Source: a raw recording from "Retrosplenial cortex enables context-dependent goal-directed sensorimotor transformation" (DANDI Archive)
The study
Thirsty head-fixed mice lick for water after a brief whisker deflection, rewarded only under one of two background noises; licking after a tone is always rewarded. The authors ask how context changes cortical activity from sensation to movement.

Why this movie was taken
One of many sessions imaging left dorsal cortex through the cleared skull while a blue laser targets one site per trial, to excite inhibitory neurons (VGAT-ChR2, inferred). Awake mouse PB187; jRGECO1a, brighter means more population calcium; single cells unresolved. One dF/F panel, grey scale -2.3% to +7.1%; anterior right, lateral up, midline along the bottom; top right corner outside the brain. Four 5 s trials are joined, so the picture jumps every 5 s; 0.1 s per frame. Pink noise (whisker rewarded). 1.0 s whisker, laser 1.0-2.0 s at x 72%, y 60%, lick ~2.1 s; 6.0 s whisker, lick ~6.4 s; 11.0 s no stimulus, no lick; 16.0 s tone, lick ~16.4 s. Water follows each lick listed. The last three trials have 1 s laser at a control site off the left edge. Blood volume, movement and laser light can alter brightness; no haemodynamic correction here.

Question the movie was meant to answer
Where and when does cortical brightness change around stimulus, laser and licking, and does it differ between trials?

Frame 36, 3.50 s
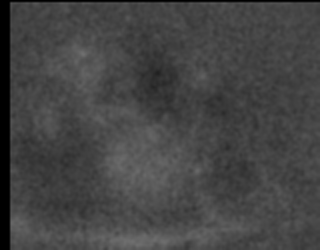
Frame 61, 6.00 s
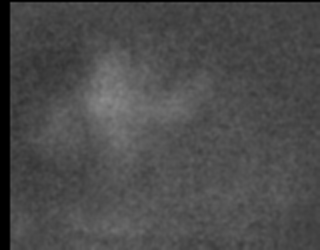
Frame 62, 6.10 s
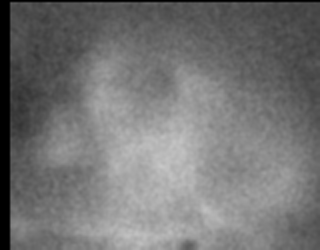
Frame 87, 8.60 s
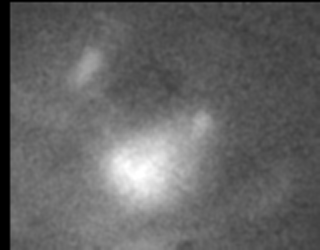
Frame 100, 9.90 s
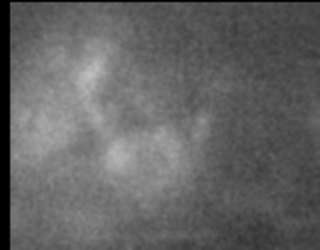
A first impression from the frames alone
The two foci active in the idle burst match two less active pockets around licking. Frames: the lateral patch that bursts at 11.9 and 12.9 s lies at about the same place as a rounded dim pocket enclosed by active cortex at 6.1-7.3, 15.9 and 16.4-17.3 s, and at 2.2-2.8 s. Its weaker frontal partner lies near the pocket inside the frontal arc at 2.8, 6.8, 16.4 and 17.0 s, including trials without light there. Earlier notes treat the bursts and pockets separately. Inference: these may be two nodes of one coupled face or whisker sensorimotor network that is held back while the licking and body network is active, and released in quiet periods. This could be active suppression or merely non-recruitment.

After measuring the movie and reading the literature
Paired face-area spots, unevenly recruited at licking
A side spot and a frontal spot in the mouse cortex tended to brighten together between licks in 5 of 5 calcium movies (three mice, weakly in one), but around licking both brightened in 10 of 10 trials, and both rose less than their surroundings in only 3 of 10, all from one mouse.

The first reader saw two patches flare in an idle trial where two dim pockets appear around licking, and suggested a coupled face network that licking holds back. The tests that speak against this come first.

Both patches grow brighter in 10 of 10 lick trials. In trial 2 the frontal patch reaches 3.4%, above its 2.0% in its own flare. 'Less active' therefore means less raised than the neighbours. Measured from each trial's own starting level, both patches lag their surroundings in 3 of 10 trials: 1 of 3 here, 2 of 2 in another PB187 session, 0 of 5 in PB188 and PB189. The frontal lag alone is present in 5 of 5 PB187 trials and near zero in the other mice. In this movie it is not an outlier among sites in two of three trials, and the overall burst-to-pocket match is borderline (5.5%).

The resting partnership holds better. Between trials the sites co-vary in 5 of 5 calcium movies (r 0.43-0.83), more than about 96% or more of equally distant pairs. Seeds in the lateral site give a frontal maximum within about 15 px in all five. But PB188 loses the effect without its brightest frames or after global regression, rec_16214046 is diffuse, and the reverse seed peaks off-centre or elsewhere. The tdTomato mouse lacks the coupling in quiet frames, yet shows r 0.76 in active ones, so the control supports a calcium origin at rest only.

Could processing have made it? The dF/F baseline is taken per pixel within the clip, and local contrast and percentile subtraction can turn a weak rise into a dark pocket; the pre-stimulus correction removed the lateral one in two trials. A fixed low gain near a vein could give the frontal one in PB187. Joined trials, 0.1-0.15 s averaging, light scatter and high-pass filtering blur timing and can add correlation; distance-matched pairs and halves limit but do not exclude this. Excerpts of a few trials cannot give rates.

The likely biology is ordinary: face sensory fields project to matched frontal fields, and spontaneous barrel-motor co-activation is established (nearest paper opened: PMC5328594). The source paper maps pre-stimulus correlations among whisker, orofacial and frontal areas. A lip, nose or front-whisker identity is inferred from approximate atlas positions. Suppression is untested here; it is known for tongue-jaw cortex in a delayed-lick task.

What remains new is a spatial coincidence in one mouse. Averaged no-laser trials, face video and haemodynamic correction would decide whether it means anything.

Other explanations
Active suppression of the pair at licking (about 10%). For: in PB187 the frontal contrast drops abruptly after stimulus onset, from 0.01 to -0.71 by frame 64 in trial 2, from about 0 to -0.55 at the tone, and to about -1.1 in both trials of rec_16214046; genuine orofacial suppression is known in a related task. Against: signal rises at both sites in 10 of 10 trials; joint deficit in only 3; PB189's lateral site rises more than its surround (+0.08, +1.34).
Fixed low optical gain or vessel in PB187 (about 15%). For: frontal deficit confined to one animal, beside a visible vein, appearing in step with the broad rise; in rec_16214046 the frontal slope against its surround is 0.76 both quiet and active, and contrast tracks global brightness at r = -0.82. Against: in the main movie the slope is 1.08 quiet and 0.89 active, with a local bright focus in bursts.
Haemodynamics or movement (about 5%). For: no correction; tdTomato sites co-vary in active frames. Against: tdTomato frontal contrast at licking is -0.00 to +0.03 and its quiet coupling is absent.

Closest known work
Nearest: PMC5328594 (opened by keyword): barrel cortex spiking maps onto focal barrel and motor cortex activity in spontaneous recordings, matching axonal projections and seed-pixel maps. Same: resting sensory-frontal pair. Differs: no licking comparison. Left as new: only the spatial match of a resting pair with under-recruitment at licking, seen for both sites in 3 of 10 trials of one mouse.
PMC4909937 (opened by keyword): barrel seeds give remote motor islands in head-fixed mice, data include water reward. Differs: no pockets in the passages read.
PMC6859494 (opened by keyword): C2 whisker and tongue-jaw stimulation each evoke a sensory and then a frontal spot. Same: matched sensory-frontal layout. Differs: evoked, light anaesthesia.
PMC8285666 (opened by keyword): transient decrease in tjS1/tjM1 after a whisker cue in a delayed-lick task, in imaging and firing. Differs: true decrease, other area, before licking.
PMC13313688 (source, opened by keyword): above.
PMC7332290 and PMC13346651: seen in search only, not opened.

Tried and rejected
'Held back' in the literal sense: signal rises at both sites in 10 of 10 lick trials. Lateral pocket in every lick trial: fails at 1.0 s and 16.0 s. Contrast correlation over all frames as evidence: tdTomato gives 0.56 and, high-pass filtered, 0.77. Laser light inflating the trial 1 frontal surround: no change when excluded. Bursts alone driving the coupling: without the 8 brightest frames r stays 0.40-0.78 in four calcium movies, 0.26 in PB188. A lead of one site: none convincing; correlation peaks at zero lag at 0.1-0.15 s sampling. My first draft said the frontal seed returns the lateral site in all movies; that was too strong and is corrected.

